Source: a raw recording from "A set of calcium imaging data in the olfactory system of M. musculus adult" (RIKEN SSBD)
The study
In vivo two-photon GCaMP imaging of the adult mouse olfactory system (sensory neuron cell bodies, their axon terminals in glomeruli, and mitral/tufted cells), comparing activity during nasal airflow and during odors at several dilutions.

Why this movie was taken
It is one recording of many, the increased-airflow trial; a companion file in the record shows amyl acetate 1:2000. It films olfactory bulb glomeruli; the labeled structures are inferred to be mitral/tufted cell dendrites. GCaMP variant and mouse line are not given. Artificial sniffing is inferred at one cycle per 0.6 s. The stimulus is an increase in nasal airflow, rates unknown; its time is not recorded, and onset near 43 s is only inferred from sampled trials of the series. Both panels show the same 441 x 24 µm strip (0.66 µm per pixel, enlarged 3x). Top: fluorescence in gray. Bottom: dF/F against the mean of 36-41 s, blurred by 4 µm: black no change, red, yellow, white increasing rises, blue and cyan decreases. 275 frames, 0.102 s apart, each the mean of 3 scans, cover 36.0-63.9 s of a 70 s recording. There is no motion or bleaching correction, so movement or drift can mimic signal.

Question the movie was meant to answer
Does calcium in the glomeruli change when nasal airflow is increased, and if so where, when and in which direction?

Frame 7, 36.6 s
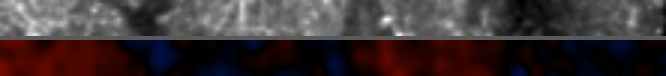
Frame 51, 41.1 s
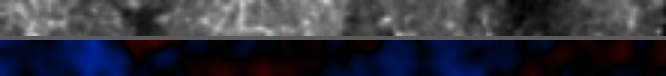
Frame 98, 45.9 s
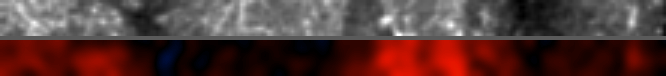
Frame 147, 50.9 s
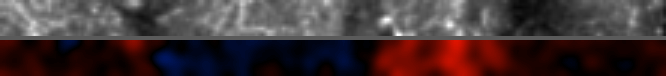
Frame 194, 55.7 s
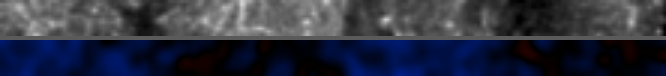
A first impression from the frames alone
Responding area contains a sustained core and a more phasic neighbouring strip. Seen: both parts are strongly raised at 43.9, 46.3, 51.1 and 53.5 s, but at 47.1 and 48.7 s the core stays clearly raised while the strip falls close to baseline. A thin darker line separates them. Within the core, the rise becomes concentrated in a column on the strip's side by 50.9-53.5 s, whereas at 43.9 s both sides of the core were strong. Inference: these could be two glomeruli, or compartments of one glomerulus with different tufts (mitral versus tufted, or different inhibition), one holding a standing calcium load and one following each sniff. The notes treat the area as one glomerulus.

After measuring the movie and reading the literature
Strip and core differ slightly, not two units
In one airflow trial, a dim strip beside the main responding area of a mouse olfactory bulb keeps slightly more of its breath-by-breath signal relative to its slow rise, but it otherwise follows the main area closely and shows no sign of being a separate unit.

The tests that would settle this, repeat airflow trials, other depths and cell identity, cannot be run. What follows is one area, in one airflow and one odor trial.

When airflow rises near 43 s, core and strip brighten together and ride down a decaying plateau with a transient on every 0.6 s sniff. The strip is about six tenths as strong. The proposed contrast of a standing load against a sniff follower fails: both parts do both, and the core has the larger sniff swings. The strip still stood 11-12% up at 47.1 and 48.75 s, the same as at 53.5 s, which was called strongly raised. Weak signals reach the black end of the colour map first, and widely spaced frames alias the sniff; that step is inference.

A smaller difference is real in this trial. Relative to its mean rise, the strip's sniff signal exceeds the core's in 18 of 20 cycles, by 1.19 on average, with intervals excluding one in gray fluorescence and in the panel. Gain, detector offset and averaging three scans cannot create it, as they act on both parts alike. It is largest at 45-49 s, when the strip's slow rise sags about 3% dF/F below the scaled core. The cause is untested. The opposite flank loses its slow rise faster still while keeping its sniffs, so mixed light from surrounding or out-of-focus tissue is possible. Against that, the flank does not recover as the strip does, and the strip's two halves are alike.

Does this make two units? Probably not. Phase agrees within one degree and a scaled core explains 96% of strip variance. In the less blurred gray image with a wide gap, correlation distance across the line is 0.021, like the core interior, against 0.228 at the outer edge; with a narrow gap a slight bump remains, 0.028 against 0.013-0.020. With amyl acetate the strip index exceeds the core's in only 10 of 19 cycles, while the next glomerulus lags by 53°.

The late concentration in the strip-side column is confirmed here. That column has larger sniff transients in both movies, but this is not a full account, because the left/right mean ratio drifts with airflow and hardly with odor.

In-plane motion is too small to matter; axial motion, and any effect of one narrow 24 µm plane standing for a whole glomerulus, remain open. Sister output cells of one glomerulus are already known to differ in inhalation timing (PMC6597857). What is left is a weak, unrepeated gradient. The source paper could not be read.

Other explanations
1. Two glomeruli split at the thin line: about 5%. For: index ratio 1.19, slight narrow-gap bump. Against: shared phase, no wide-gap step, index difference absent with odor. The remaining 10% is undecided, such as tissue of another unit above or below the strip.

Causes of the small residual, all untested:
2. A slowly falling surround or out-of-focus signal mixed into the shoulder: about 45%. For: the opposite flank falls 18, 6.8, 0.1% while its sniff amplitude stays 8.3, 6.3, 5.5%. Against: the strip recovers after 49 s while that flank does not; near and far halves of the strip have equal indices (ratio 1.01); adding the left region as a regressor gave zero weight.
3. Weak within-glomerulus diversity (different tufts or inhibition): about 30%. For: 18/20 cycles; left/right mean inside the core also drifts. Against: one trial, no cell identity, absent with odor.
4. Axial motion or unknown: about 25%. In-plane shifts average at most 0.06 px in the responding area during stimulation, and a known 1 px shift was recovered. Axial motion cannot be tested.

5. Detector offset, colour scale, blur: explain the near-black look but not the 1.19 ratio. Saturation at most 0.6% in any column block.

For the late column: a standing amplitude difference shared by both trials contributes, but it is not sufficient, because the airflow mean ratio falls by 0.2 while the odor ratio barely moves (0.99 to 0.95 panel).

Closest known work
Nearest opened: PMC6597857 (passages read). Artificial inhalation with GCaMP6f in mouse; diverse inhalation-linked timing even among sister tufted cells of one glomerulus. Same: inhalation-paced calcium, diversity within a glomerulus. Different: single odor inhalations at 0.25 Hz and cell bodies, not zones of tuft signal during airflow. Left as new: at most a weak spatial gradient in one airflow trial, cause unknown.

PMC5890244 (passages read): sister mitral/tufted cells diverge depending on the stimulus; electrodes, awake mice, odors.

PMC8059884 (passages read): tonic or respiration-coupled glutamate signals by glomerulus and odor; no split inside a glomerulus in the passages read.

PMC6175855 (passages read): neuropil of one glomerulus, treated as one signal.

PMC8270923 (abstract only): varied presynaptic patterns within single Xenopus glomeruli.

PMC13116878 (abstract only): compares basal and airflow-evoked activity between glomeruli.

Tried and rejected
My first boundary test used only the blurred panel with narrow separation, which favours finding no boundary; it was redone in gray fluorescence with wider gaps and the conclusion held. Single-cycle resampling was replaced by 4-cycle blocks; the airflow difference survived. Core-light spread alone is unlikely, since the strip's near half is not more core-like. The left region as an added source was rejected (zero weight); adding right and control raised R2 only from 0.963 to 0.969. Duplicate frames: none. Column blocks: airflow indices 0.72-0.82 in core and 0.90-0.91 in strip; odor 0.80-1.01 and 0.83-0.91. The airflow blocks do not overlap, which goes against my reading; the odor blocks do.

